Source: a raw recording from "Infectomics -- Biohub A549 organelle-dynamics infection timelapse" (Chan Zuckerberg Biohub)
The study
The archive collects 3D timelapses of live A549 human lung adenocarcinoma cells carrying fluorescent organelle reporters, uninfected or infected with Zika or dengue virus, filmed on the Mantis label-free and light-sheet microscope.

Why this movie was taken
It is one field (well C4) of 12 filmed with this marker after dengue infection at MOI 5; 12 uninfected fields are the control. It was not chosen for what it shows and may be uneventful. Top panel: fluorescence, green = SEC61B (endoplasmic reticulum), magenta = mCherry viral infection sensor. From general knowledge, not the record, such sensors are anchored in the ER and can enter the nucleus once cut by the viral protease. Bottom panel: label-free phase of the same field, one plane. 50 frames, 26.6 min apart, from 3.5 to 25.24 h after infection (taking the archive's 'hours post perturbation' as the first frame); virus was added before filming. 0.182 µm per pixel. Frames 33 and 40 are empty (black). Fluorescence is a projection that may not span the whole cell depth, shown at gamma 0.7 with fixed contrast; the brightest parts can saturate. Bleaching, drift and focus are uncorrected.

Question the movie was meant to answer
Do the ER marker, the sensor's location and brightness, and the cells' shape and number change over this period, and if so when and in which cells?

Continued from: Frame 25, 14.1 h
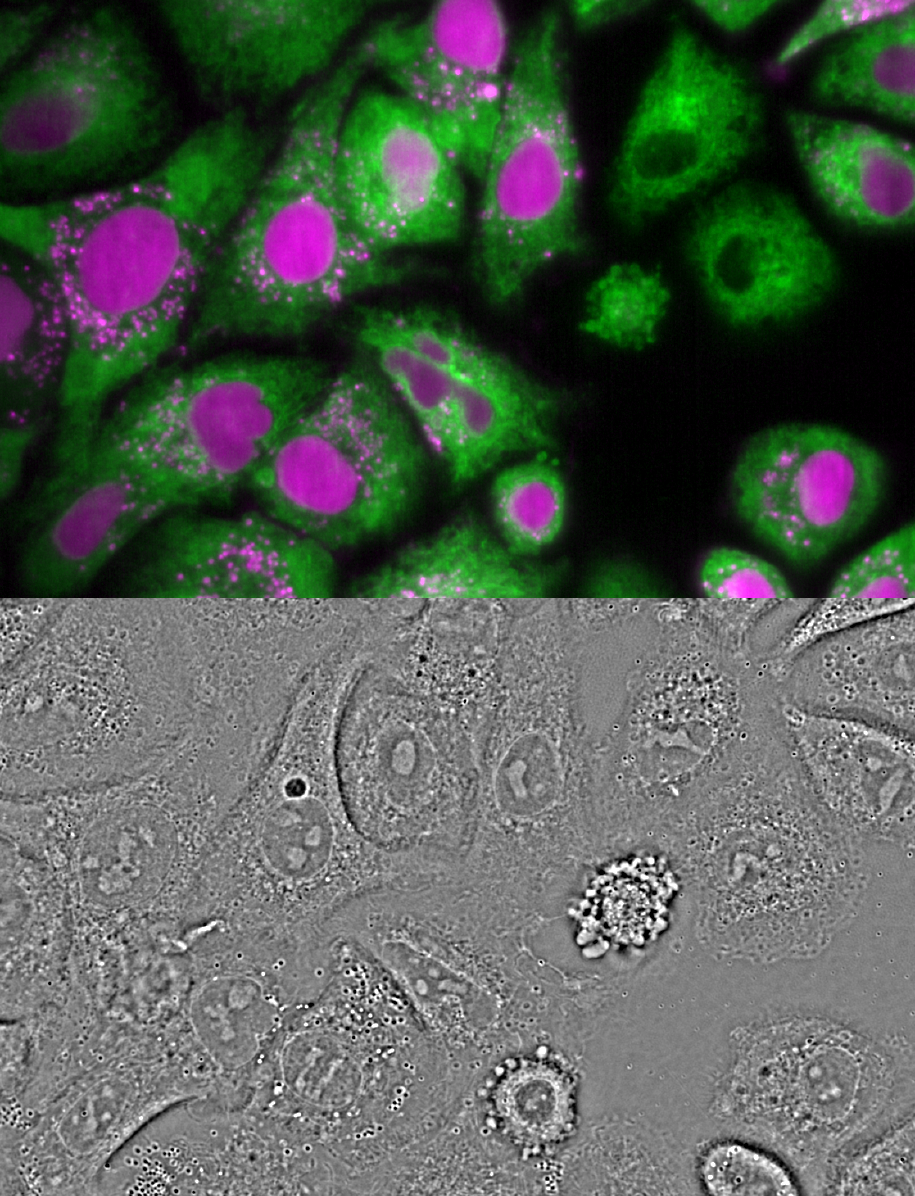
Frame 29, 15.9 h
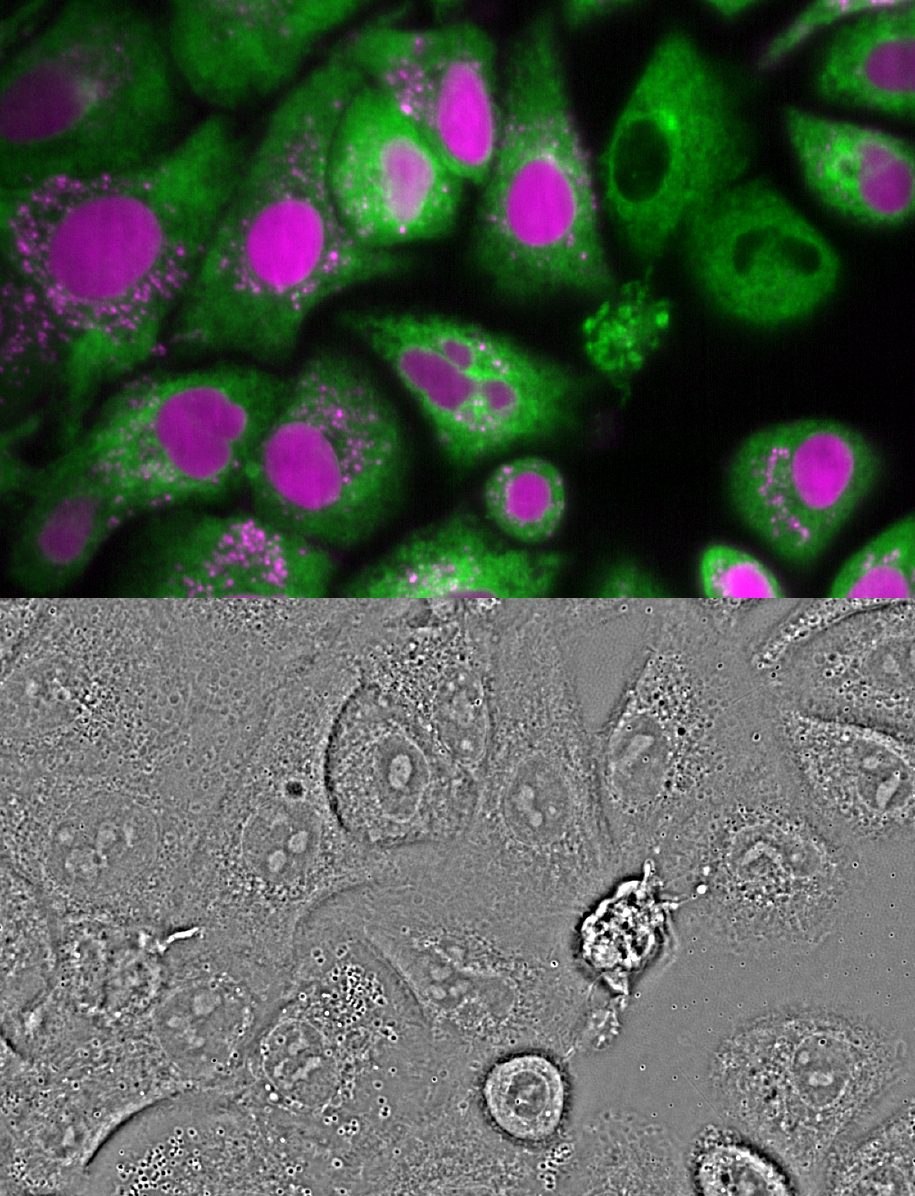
The collapsed SEC61B-rich cell now breaks up, confirming death and strengthening the case for apoptosis. Its blebs lengthen into beaded protrusions by 14.6 h and scatter farthest at 15.0 h, then the remains draw into a ragged cluster by 15.5 h. SEC61B persists in separate fragments, so ER membrane is being parcelled into the debris. Strands of debris reach a daughter and the compact cell, but no engulfment is evident.

The compact cell stops blebbing by 15.0 h and becomes smooth, though still round. Its nucleus keeps mCherry and a nucleolus, so this second episode was reversible too. The compact cell at the lower edge, with a very bright mCherry nucleus, starts blebbing by 15.5 h; similar stress or early death is possible.

The central nucleus keeps its lobes and moderate mCherry, while both daughters' nuclei remain dark. Other nuclei change little. The cell bordering the gap ruffles briefly, and the newcomer from the upper edge squeezes between neighbours, its nucleus elongated, so infection-sensor signal does not preclude motility.

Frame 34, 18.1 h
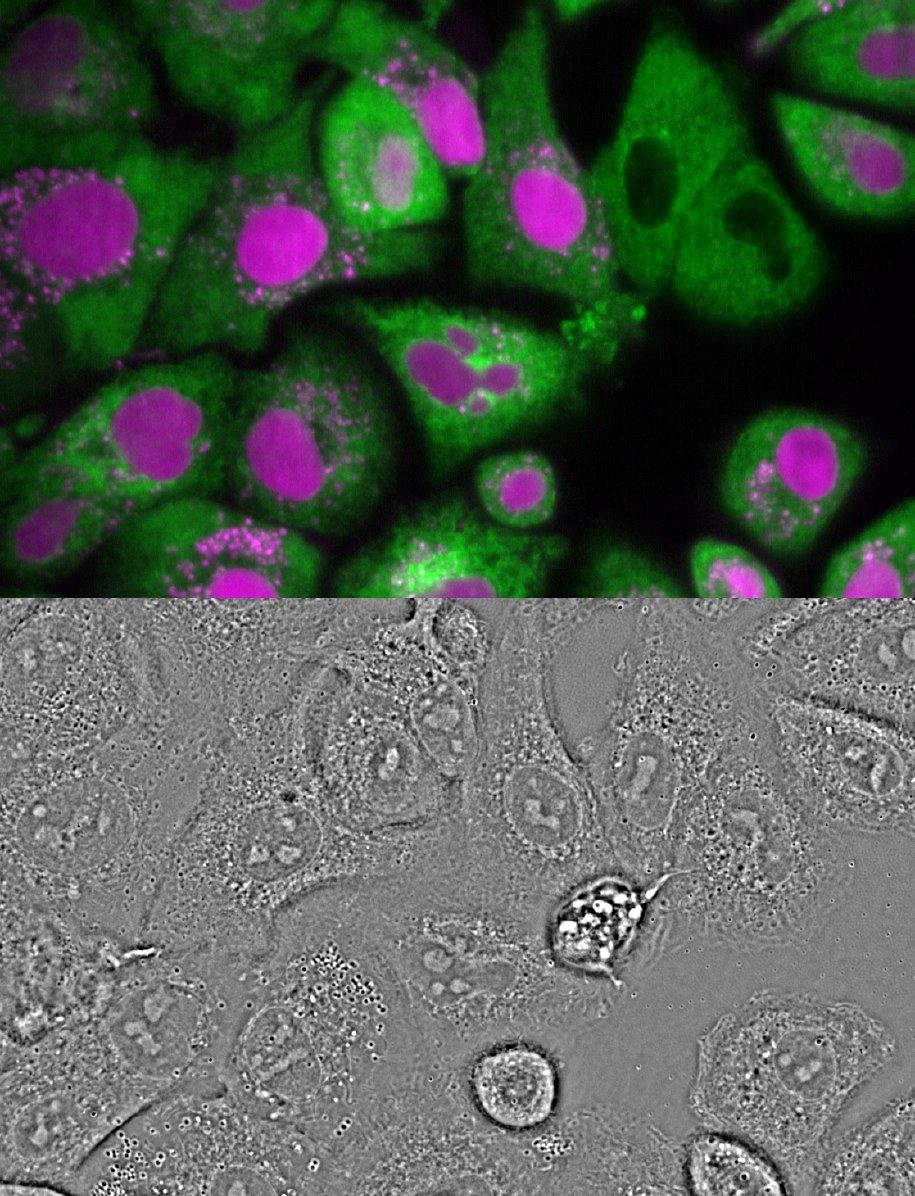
The dead cell's remains consolidate while the neighbours close in around them. Their SEC61B-positive area contracts between 16.8 and 17.3 h, but the fragments that remain are still about as bright as the ER of living neighbours, so ER membrane persists in the debris and some of it has probably moved out of the optical section as the remains round up. In phase, the ragged cluster becomes a granular body on a few strands. The central cell's ER-filled margin now reaches it; this could precede engulfment, but none is visible.

The compact cell blebs a third time at 16.8–17.3 h, with SEC61B entering the blebs, and is smooth by 18.1 h. Such repeated recovery suggests cycles of cortical contraction and poor adhesion, though a cell under growing stress could also behave this way. The blebbing cell at the lower edge also survives.

The central nucleus shows an additional small mCherry-tinted lobe from 16.4 h, supporting continued envelope remodelling, and its mCherry still creeps up. The daughters broaden their contact, and their nuclei remain dark. Elsewhere nuclear mCherry has levelled off, well below the display limit, and slips in the large left cell, so release no longer outpaces loss or bleaching there.

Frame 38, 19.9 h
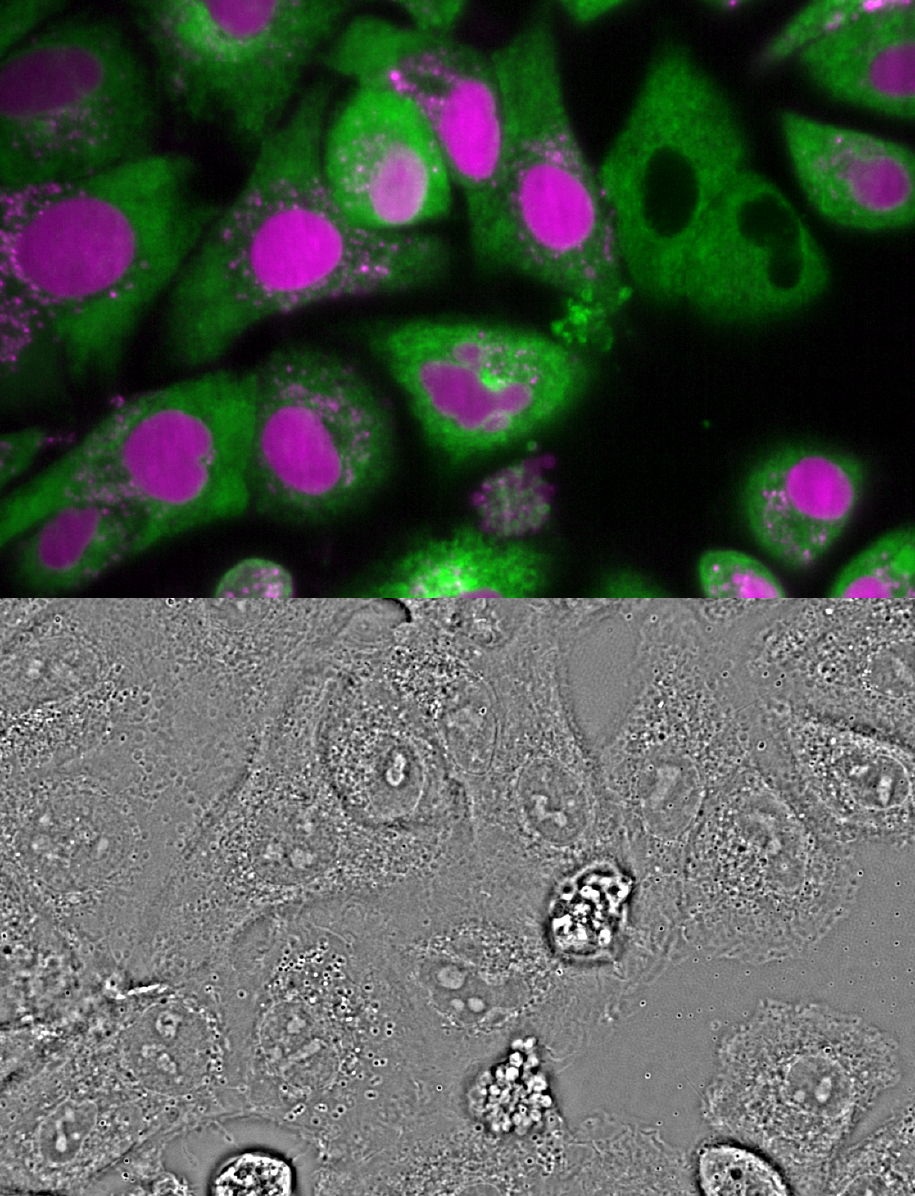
Two sensor-positive cells now collapse. The compact cell, which had recovered from three blebbing episodes, is smooth and round with an intact mCherry nucleus at 19.0 h, but by 19.5 h it has broken into a cluster of small beads. Its nuclear outline is gone, SEC61B is dim and mCherry is scattered among the beads, which fits apoptosis; its earlier recoveries did not protect it. A spread, puncta-rich cell at the lower edge contracts between 18.6 and 19.0 h into a blebbed ball. It is smoother by 19.9 h but shows no clear nucleus, so death is likely, not certain. Both had strong nuclear mCherry beforehand, and three uninfected fields filmed alongside show no such collapse, so infection is the likely driver, though handling differences between wells and the effect of virus exposure itself are not separated.

As that cell retracts, the paired cell beside it spreads, meeting its rounder neighbour along a straight border. The central nucleus broadens the bridges between its lobes, supporting one multilobed nucleus, and keeps gaining mCherry. The daughters' nuclei stay dark, while other surviving nuclei change little.

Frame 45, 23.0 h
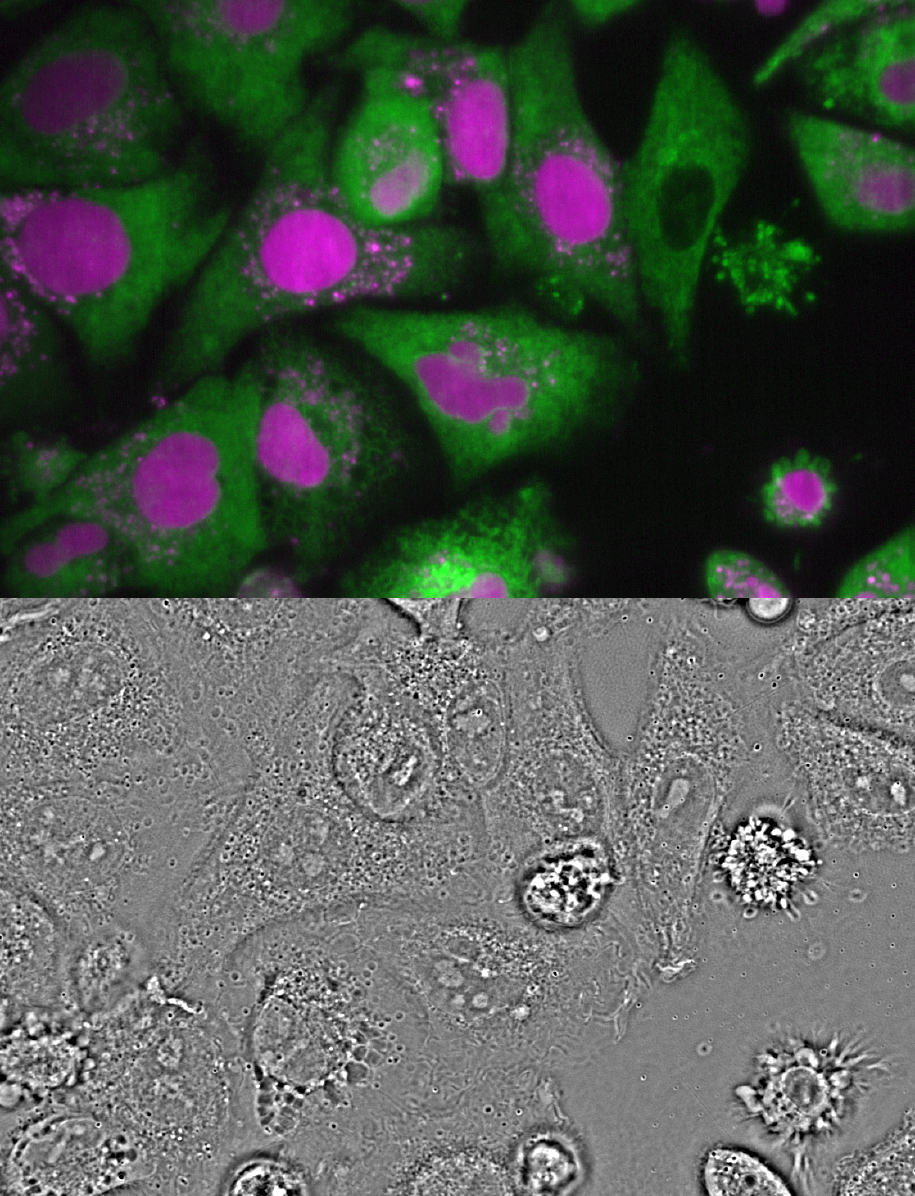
Cell loss now spreads, taking cells with and without a sensor signal. The right-hand daughter goes first: ER closes over its nuclear clearing by 21.2 h, and by 21.7 h it has collapsed into a blebbed ball that grows spiky as SEC61B breaks into granules, which fits apoptosis. It shows no mCherry, so its infection status remains unknown. Its sister survives with a dark nucleus but narrows into a spindle, probably because it lost that neighbour's contact.

The isolated mCherry-bright cell is still spread at 22.6 h, then contracts by 23.0 h. SEC61B fills its peripheral blebs while mCherry stays in a smaller, compact nucleus, suggesting the nuclear envelope has not yet ruptured. In the same interval a sensor-positive cell at the left edge, spread at 22.6 h, becomes a blebbed ball. No such deaths occur in three uninfected fields filmed alongside, which makes dengue the likely cause even where no sensor reports it.

Two surviving cells vacuolate instead. The right-hand paired cell gains clear vacuoles from 22.1 h, and its ER thins into a coarser network; the small lower-left cell, the one that had rounded and respread, fills with similar vacuoles from 22.6 h around an intact mCherry nucleus. The compact cell's remains shrink onto the SEC61B-rich cell at the lower edge, whose ER margin reaches around them; engulfment is plausible.

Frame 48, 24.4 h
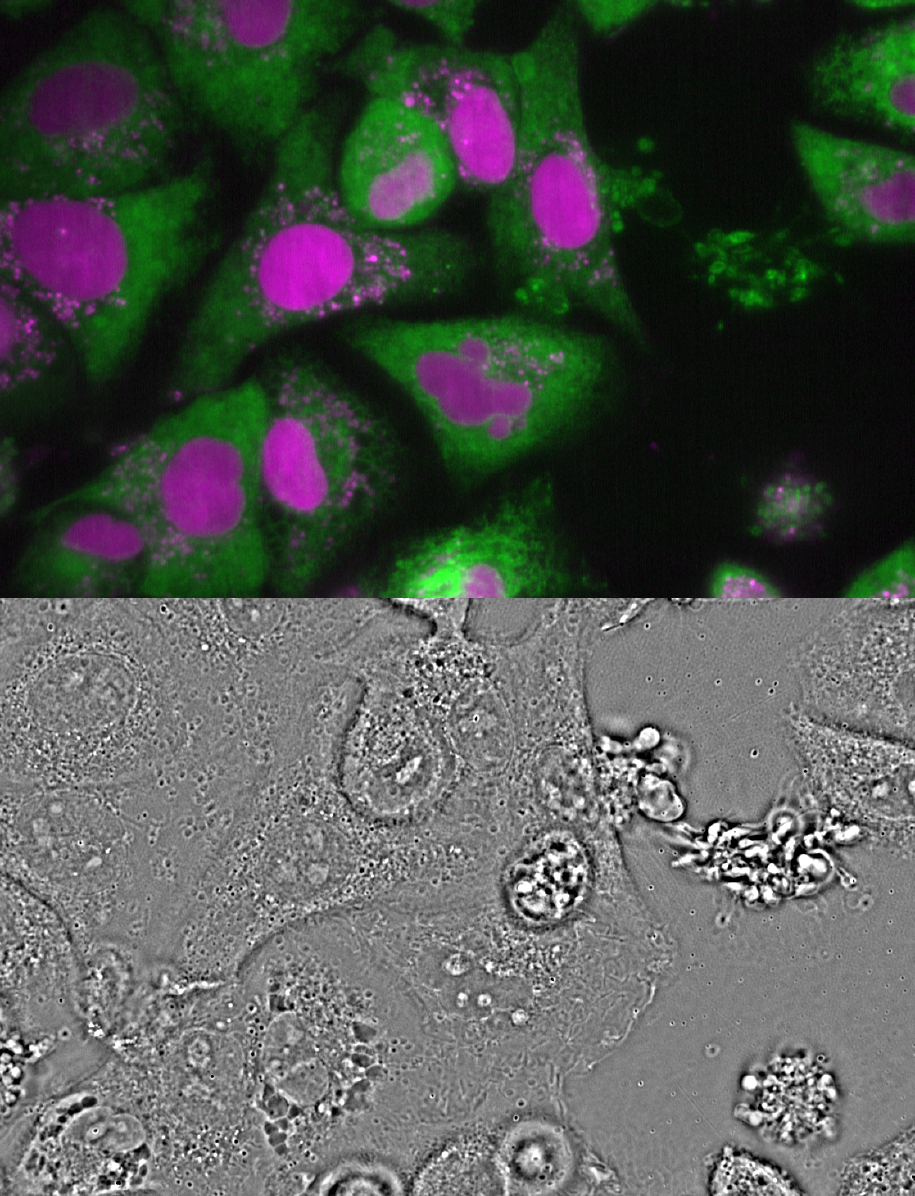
The sensor-poor daughter that had survived now dies too, so both products of the earlier division are lost. It is still a spindle with a clear, dark nucleus at 23.9 h, but by 24.4 h it has collapsed against its mCherry-positive neighbour as blebs and dim, SEC61B-rimmed vesicles with no nuclear clearing, as in apoptosis. I attributed its narrowing to lost contact; it may instead have been early detachment. Its unlabelled nucleus leaves dengue's role undecided.

The isolated cell's death is now clear. Its compact mCherry nucleus shrinks and dims at 23.5 h and becomes scattered speckles by 24.4 h, so the nucleus has probably broken up or leaked after the cell contracted. The first daughter's remains spread into beaded strands, still holding SEC61B in fragments.

The central cell pushes a broad lamella into the emptied space and keeps its lobed, moderately mCherry-positive nucleus. The vesicle-rich paired cell persists with coarse ER, so that stress has not yet become death. Other nuclei change little.

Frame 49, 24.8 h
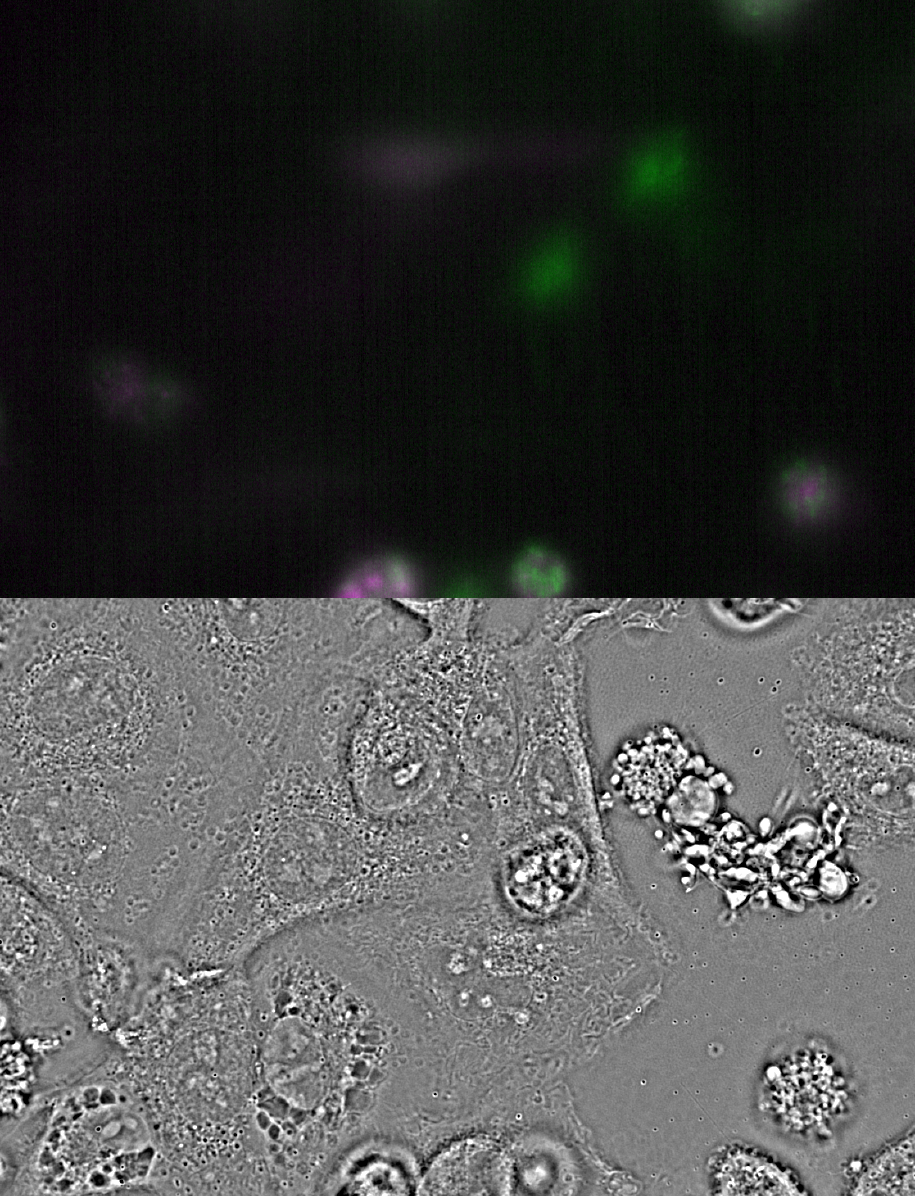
The sheet remains alive: phase still shows spread cells with nuclei and nucleoli, so the apparent loss of SEC61B and nuclear mCherry reflects an optical section that now lies above most cells, not ER collapse or sensor loss. Nuclear mCherry cannot be scored here.

This higher plane mainly catches raised bodies. The second daughter's remains have rounded into a granular, SEC61B-positive clump, pulled away from the mCherry-positive neighbour and joined to the first daughter's debris. The isolated cell's ball keeps speckled mCherry and SEC61B. The first dead cell's granular body also gives SEC61B signal, so it stands high and probably sits on its neighbours rather than inside them, still holding ER membrane more than ten hours after it collapsed.

The vesicle-rich paired cell and a lower-left cell keep large vacuoles around intact nuclei, consistent with sustained stress. A rounded body lies at the upper edge, where others were visible at 22.6–23.5 h; it may be a detached cell drifting past.

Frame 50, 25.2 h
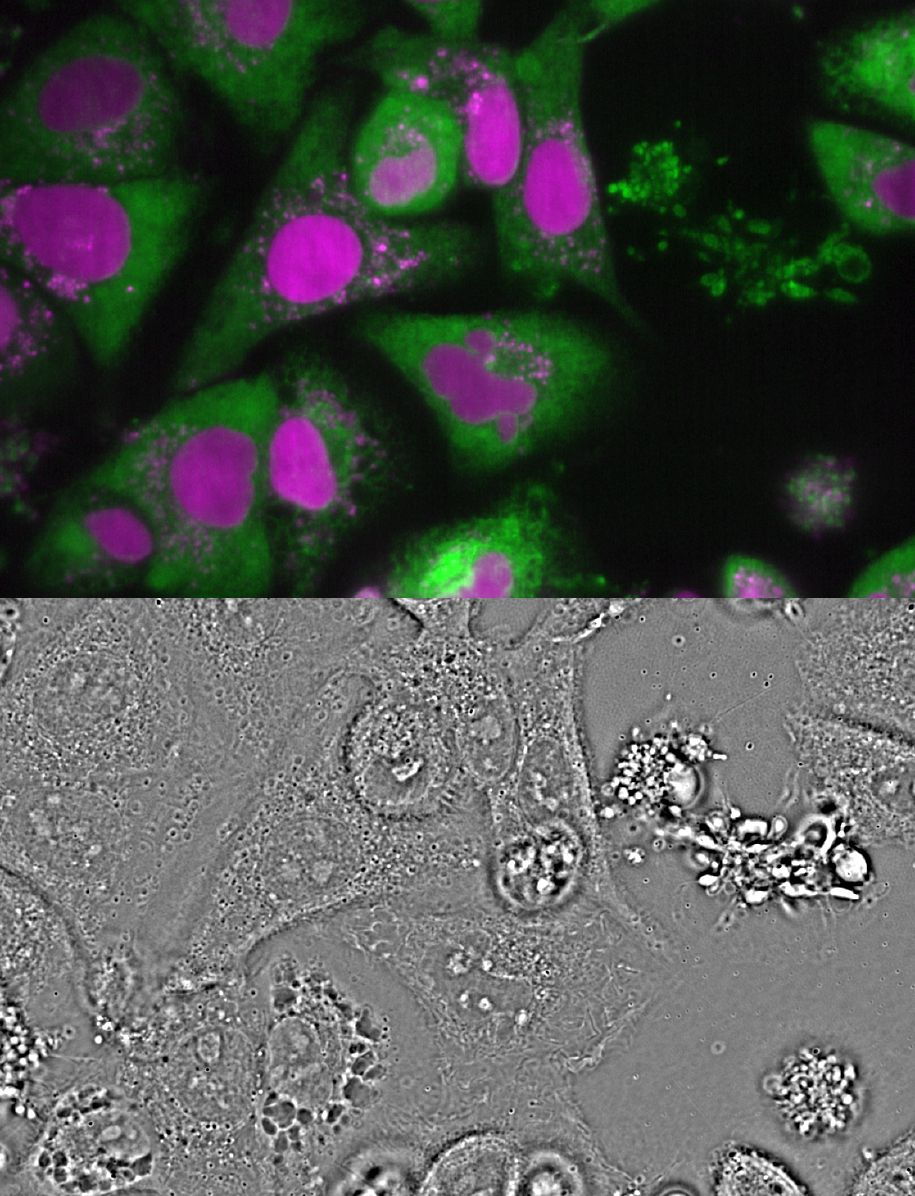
The return of the optical section to the cell layer shows that ER and nuclei survived the apparent loss at 24.8 h: SEC61B again fills the spread cells and mCherry is confined to sharp-edged nuclei plus perinuclear puncta. Nearly every surviving cell whose nucleus can be seen is now mCherry-positive, whereas nuclei in uninfected fields of the same age are still dark, so sustained sensor cleavage in infected cells is well supported. Cells with strongly positive nuclei have so far lived as well as died, and the dead daughters carried almost no sensor, so survival does not track simply with sensor signal.

The central nucleus has broad connected lobes and small buds, supporting one misshapen nucleus. The vesicle-rich paired cell keeps a bright, intact nucleus; its ER forms a coarse mesh around dark spaces where phase shows vacuoles, so vacuoles probably displace the reticulum. Most other ER lacks obvious remodelling at this resolution, but SEC61B is dim: across the cells that remain it stands at about 55% of its 3.5 h level, a little below the roughly 65–70% of uninfected fields, where bleaching probably explains most of the loss.

The daughters' debris keeps SEC61B beads and rings, while the isolated cell's remains hold only weak, mixed signal. The first dead cell's granular body persists in phase but has little signal in this lower section, again suggesting it sits on its neighbours. The rounded body at the upper edge is gone, probably detached.

